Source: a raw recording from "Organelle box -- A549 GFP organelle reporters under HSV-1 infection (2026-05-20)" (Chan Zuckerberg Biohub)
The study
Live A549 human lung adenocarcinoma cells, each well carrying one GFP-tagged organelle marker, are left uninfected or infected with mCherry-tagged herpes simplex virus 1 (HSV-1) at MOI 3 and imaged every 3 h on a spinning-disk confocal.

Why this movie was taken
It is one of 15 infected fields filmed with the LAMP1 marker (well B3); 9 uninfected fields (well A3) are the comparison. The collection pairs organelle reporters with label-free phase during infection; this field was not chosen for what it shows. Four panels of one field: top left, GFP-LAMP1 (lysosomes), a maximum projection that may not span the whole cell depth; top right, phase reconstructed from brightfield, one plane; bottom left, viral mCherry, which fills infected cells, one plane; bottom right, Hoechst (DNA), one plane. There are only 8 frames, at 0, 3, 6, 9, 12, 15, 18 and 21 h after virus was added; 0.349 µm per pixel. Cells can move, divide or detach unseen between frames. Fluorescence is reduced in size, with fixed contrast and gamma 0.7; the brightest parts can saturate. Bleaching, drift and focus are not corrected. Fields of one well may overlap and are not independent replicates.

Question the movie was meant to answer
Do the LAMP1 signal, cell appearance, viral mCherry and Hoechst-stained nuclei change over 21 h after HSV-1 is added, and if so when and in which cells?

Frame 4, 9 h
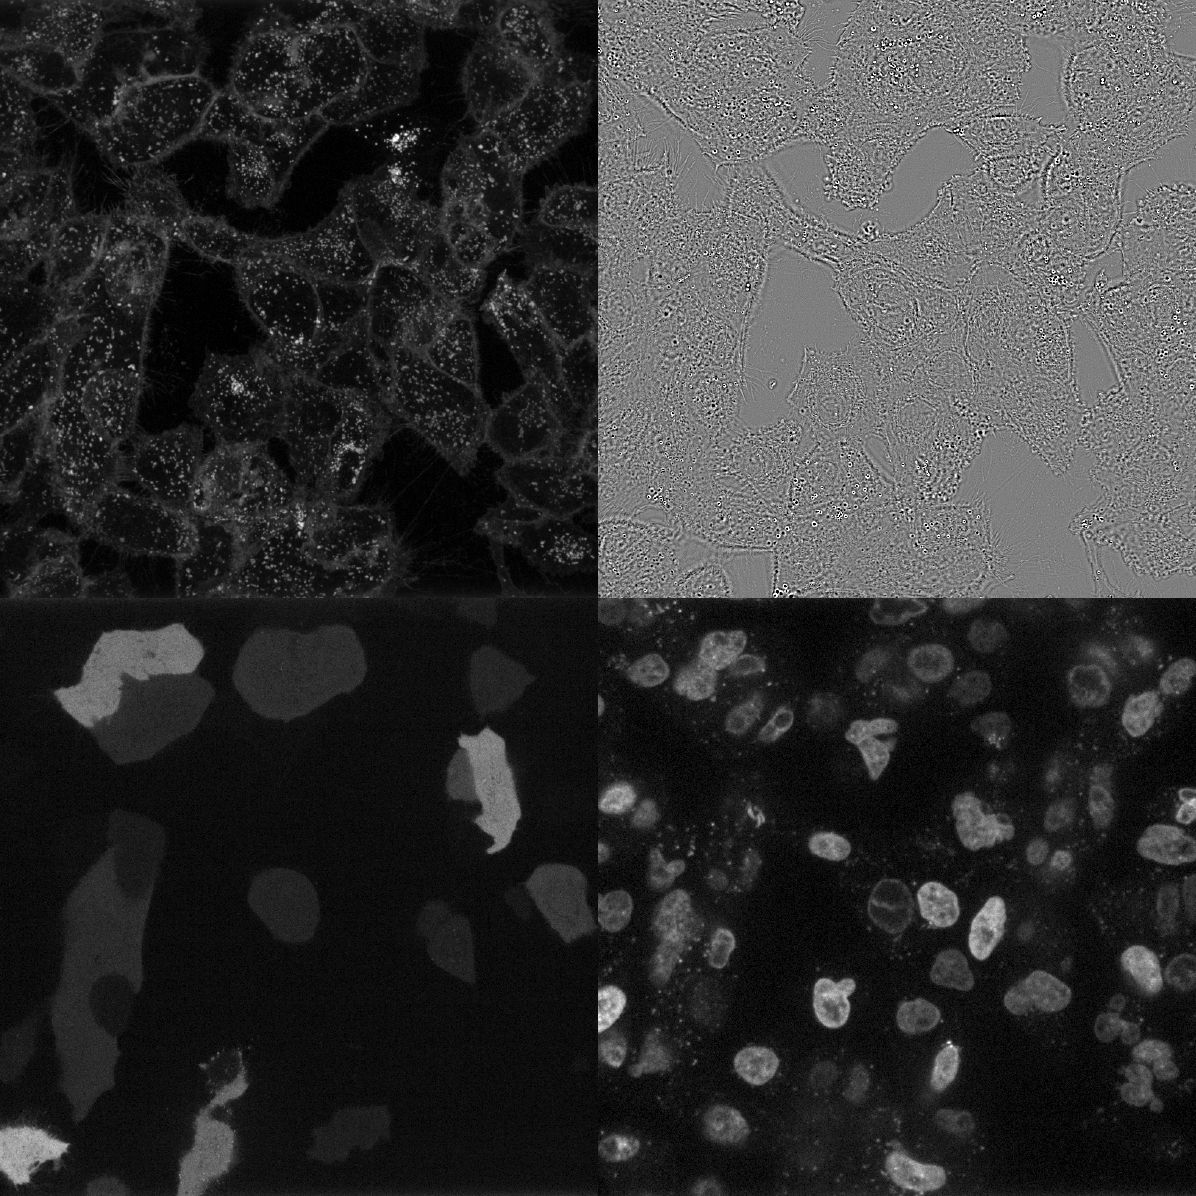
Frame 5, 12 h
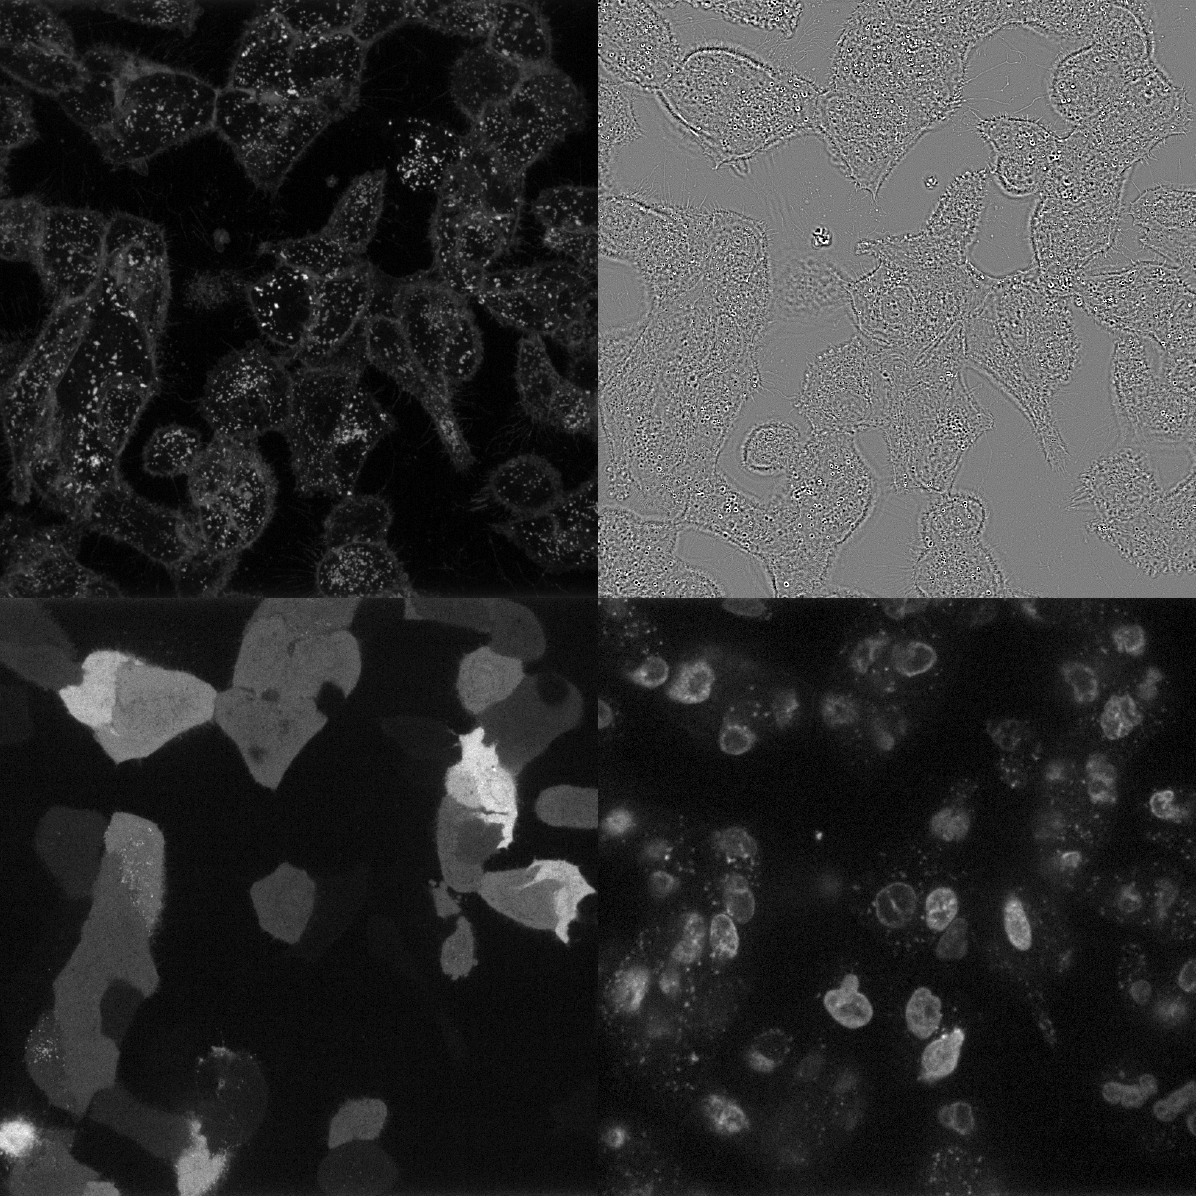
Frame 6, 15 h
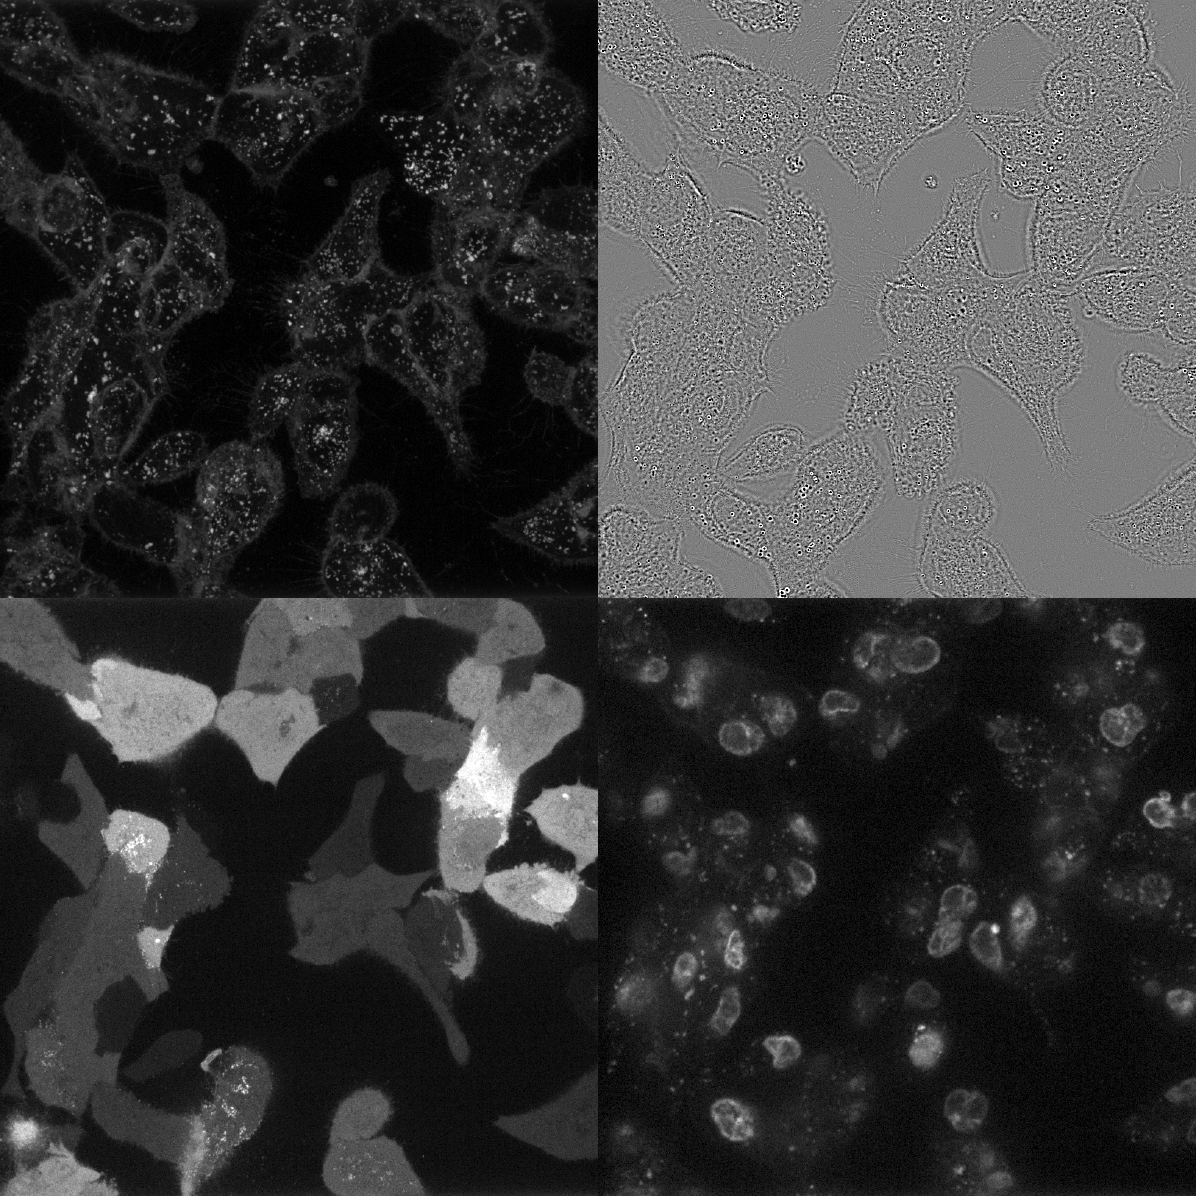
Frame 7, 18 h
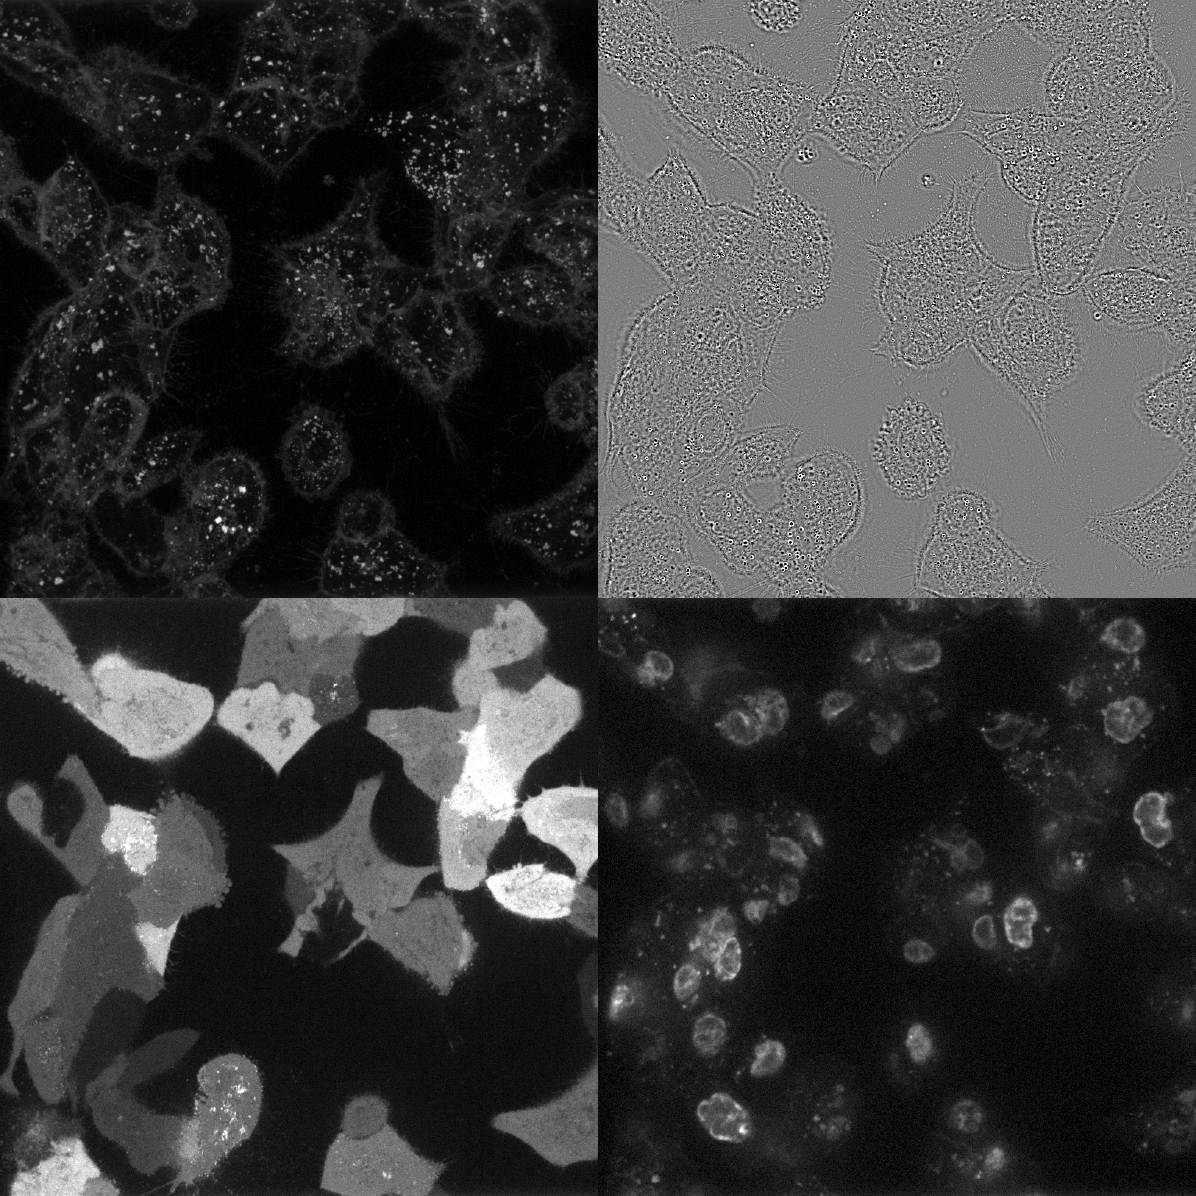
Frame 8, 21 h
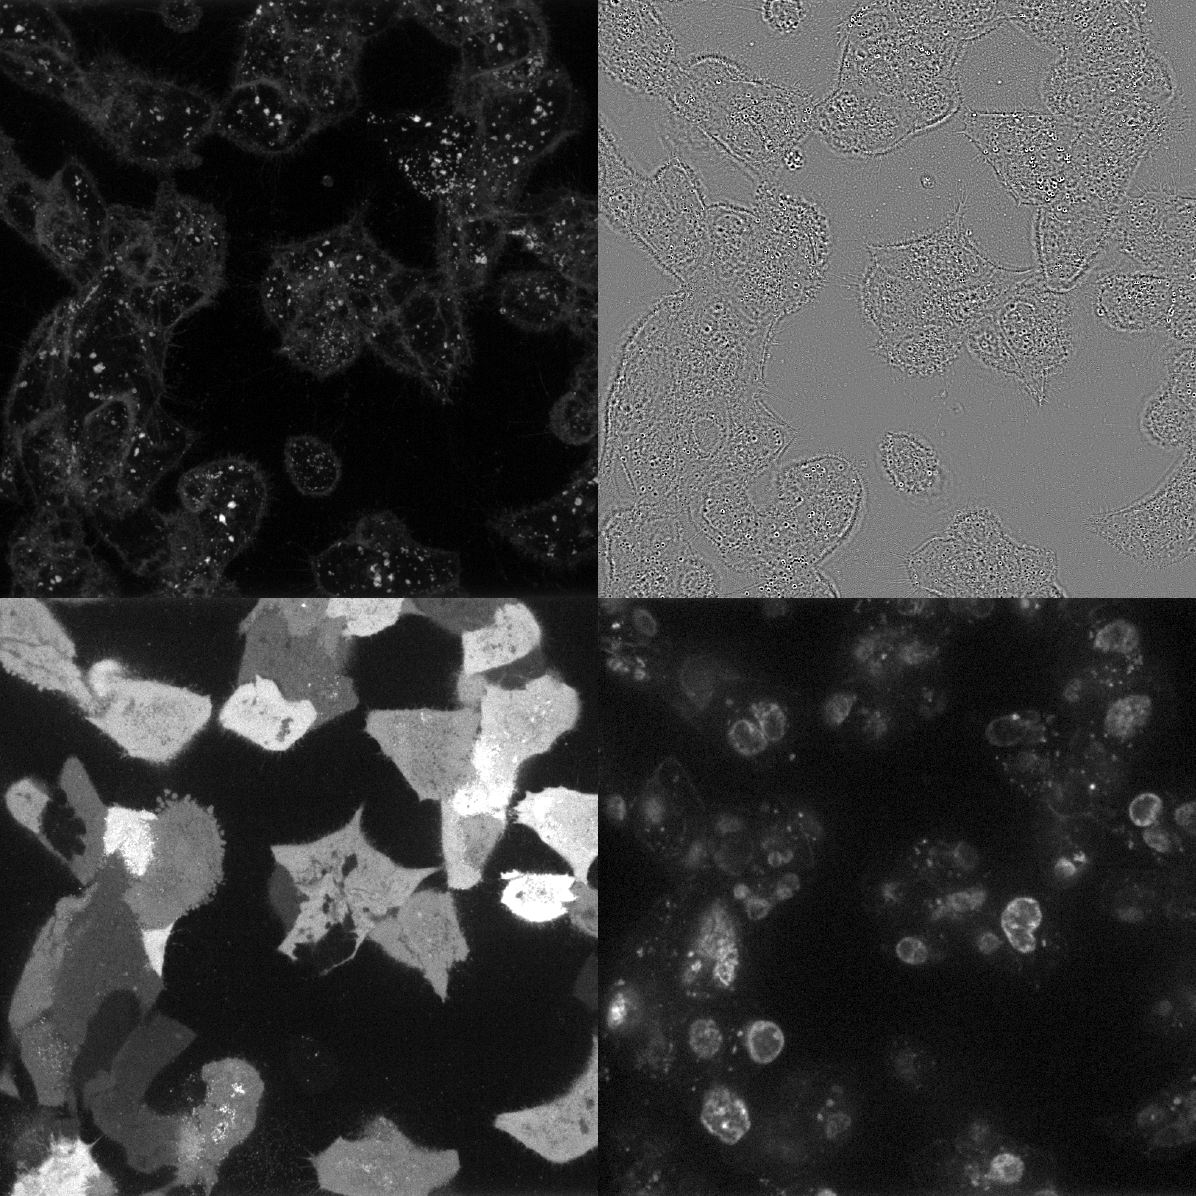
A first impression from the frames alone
Bright mCherry specks appear in cells whose diffuse mCherry is still weak. In the lower-left cell, specks and rim fragments are present over a weak fill at 12 h, and the fill is stronger by 18 h. A small dark notch beside the upper-central patch at 12 h is a dim, speckled cell at 15-18 h, and the isolated dark cell has faint specks at 21 h. An aggregate of the cell's own reporter would more naturally follow a strong fill. Specks before or without fill therefore suggest material acquired from infected neighbours, such as vesicles, cell fragments or trogocytosed cytoplasm, possibly preceding productive expression. The mostly non-coincident LAMP1 argues against simple mature-lysosome delivery but does not exclude early or LAMP1-poor phagosomes. Bright specks also occur in strongly filled cells of the left patch, so there may be two kinds.

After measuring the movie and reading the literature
Bright viral specks in barely glowing infected cells
In herpes-infected lung cells, bright specks of the virus's red reporter appear in or over cells that otherwise barely glow; whether they are scraps from infected neighbours or the cell's own reporter gathering into clumps could not be decided, and at least one cell with no glowing cell touching it in the imaged plane points to the latter.

The test that would decide this, locating the specks in depth in recipients that cannot express the reporter, cannot be run on these movies. What can be checked is that the specks exist, when they appear and how bright they are.

They exist. In the rounded lower-left cell, specks of up to 53 units accompany a fill of about 8 at 9-12 h, and the fill reaches 36 by 15 h. In the notch cell both appear between 12 and 15 h. In the isolated cell specks of up to 56 accompany a fill of 1 at 21 h. Two of two uninfected movies show only noise-level counts, and speckled dim segments recur in three of three other infected fields of the same well.

The order is mixed. Among nine speckled cells picked by eye, four had fill below 10 when specks were first seen, three gained specks and fill in the same interval, and two were weakly filled first. 'Specks before fill' is therefore a description of some cells only.

The inference of acquisition rests on own-reporter clumps needing a strong fill. One B3_9 cell speaks against that premise: at fill 15 it already has specks up to 226, with no touching mCherry-positive cell in the plane, and its large droplets appear within its nucleus. This meets the first reader's refutation condition once. In four of nine cells the first specks also outshone all nearby in-plane fill. Published HSV-1 reporters can concentrate at first appearance or aggregate in nuclei; the tag here is not recorded.

Other measurements oppose a purely self-made origin. In 58 of 60 speckled dim segments beside a bright neighbour, specks are dimmer than that neighbour, as fragments could be. My earlier correlation of speck brightness with fill fell from 0.85 to 0.28 at a fixed threshold and is withdrawn as evidence. In the rounded cell, a shrinking infected neighbour and a strand around a dark outline suggest retraction remnants, but only 7-8 of 16 specks fit its former footprint. Specks on bare glass show that shed material is present by 21 h.

Adjacency does not decide it either: 60/278 dim segments beside bright neighbours against 10/84 without, p=0.058, and no difference at 9-12 h (12/79 against 7/59).

I conclude that the specks are real, their origin is probably mixed, and transfer before expression is unproven; at MOI 3 dim cells fill anyway. HSV-1 microvesicle uptake is already published.

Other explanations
(a) Fragments taken inside recipients before expression: about 25% for a meaningful share. For: order in 4 of 9 picked cells; 58 of 60 brightness compatibility; pooled segments 60/278 beside bright neighbours against 10/84 without (p=0.058); 20-px patches 8-15% against 1-2%. Against: no difference at matched early times (9-12 h 12/79 against 7/59, p=0.63; 9-15 h 21/141 against 8/70, p=0.53); away from image borders 24/157 against 4/45. With no appreciable mCherry neighbour, 4 of 41 segments are still speckled, 3 of them at the border where a donor may be out of view.
(b) Specks or fragments in another layer, on the surface or on glass: about 40% contributing. Specks lie on bare glass by 21 h; mCherry is one plane.
(c) Lysosomal delivery: mCherry-LAMP1 r exceeds every displaced value in 3 of 20 region-times (isolated cell 0.29, two B3_9 regions 0.28 and 0.23) and is not above it in 17 of 20. In the isolated cell Hoechst correlates as well (0.32, null maximum 0.15), so shared cell texture or bleed-through is possible.
(d) Cell fusion or overlap explaining the later fill of the rounded cell: about 15%, not testable at 3 h.
(e) Noise or autofluorescence: about 2%.

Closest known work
Only passages of opened papers were read.
PMC5923088 (opened), nearest for the transfer reading: HSV-1 microvesicles attach to and enter naive cells and transmit infection. Different: purified vesicles, HOG/CHO cells, no tracked neighbours.
PMC7948757 (opened), nearest for own reporter: gC-mCherry or gM-mCherry gathers juxtanuclearly at first appearance, then spreads as smaller compartments. Different: tagged glycoproteins.
PMC3432071 (opened) and PMC4664988 (opened): tagged VP26 aggregates in the nucleus, early with some constructs. Resembles the B3_9 droplets; the tag here is unknown.
PMC12510583 (opened): perspective on virus-induced migrasomes, including HSV-2.
PMC8074074 (opened): H5N1 trogocytosis in MDCK, also A549; different virus.
PMC3312246 (opened): phagocytosis-like herpesvirus uptake; not neighbour specks.
PMC5742154 (not opened): L-particle review.
Left as new: only time-lapse examples in A549 of specks over weak fill; no mechanism.

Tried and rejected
Excess-to-fill correlation as evidence for own reporter: withdrawn as mostly a threshold effect (0.85 to 0.28). Neighbour dependence: pooled p=0.058, absent when time-matched. Footprint test: 7-8 of 16, inconclusive. Channel colocalisation: above null in only 3 of 20 for LAMP1, and not specific in the isolated cell. Segmentation merged some neighbours and includes halos. Integrated mCherry in the lower-left region rises throughout (38 to 682 thousand units), so redistribution alone does not explain that total; fusion remains untested.
Could display or projection make it? mCherry is a single plane, so its specks are not projection artefacts, but out-of-plane cells can seem to be inside. Gamma makes weak signal more visible, and was linearised. Size reduction may merge or dim specks and does not create them in uninfected fields. LAMP1 is a projection, which can create or hide coincidence. The 3 h gaps can hide order.

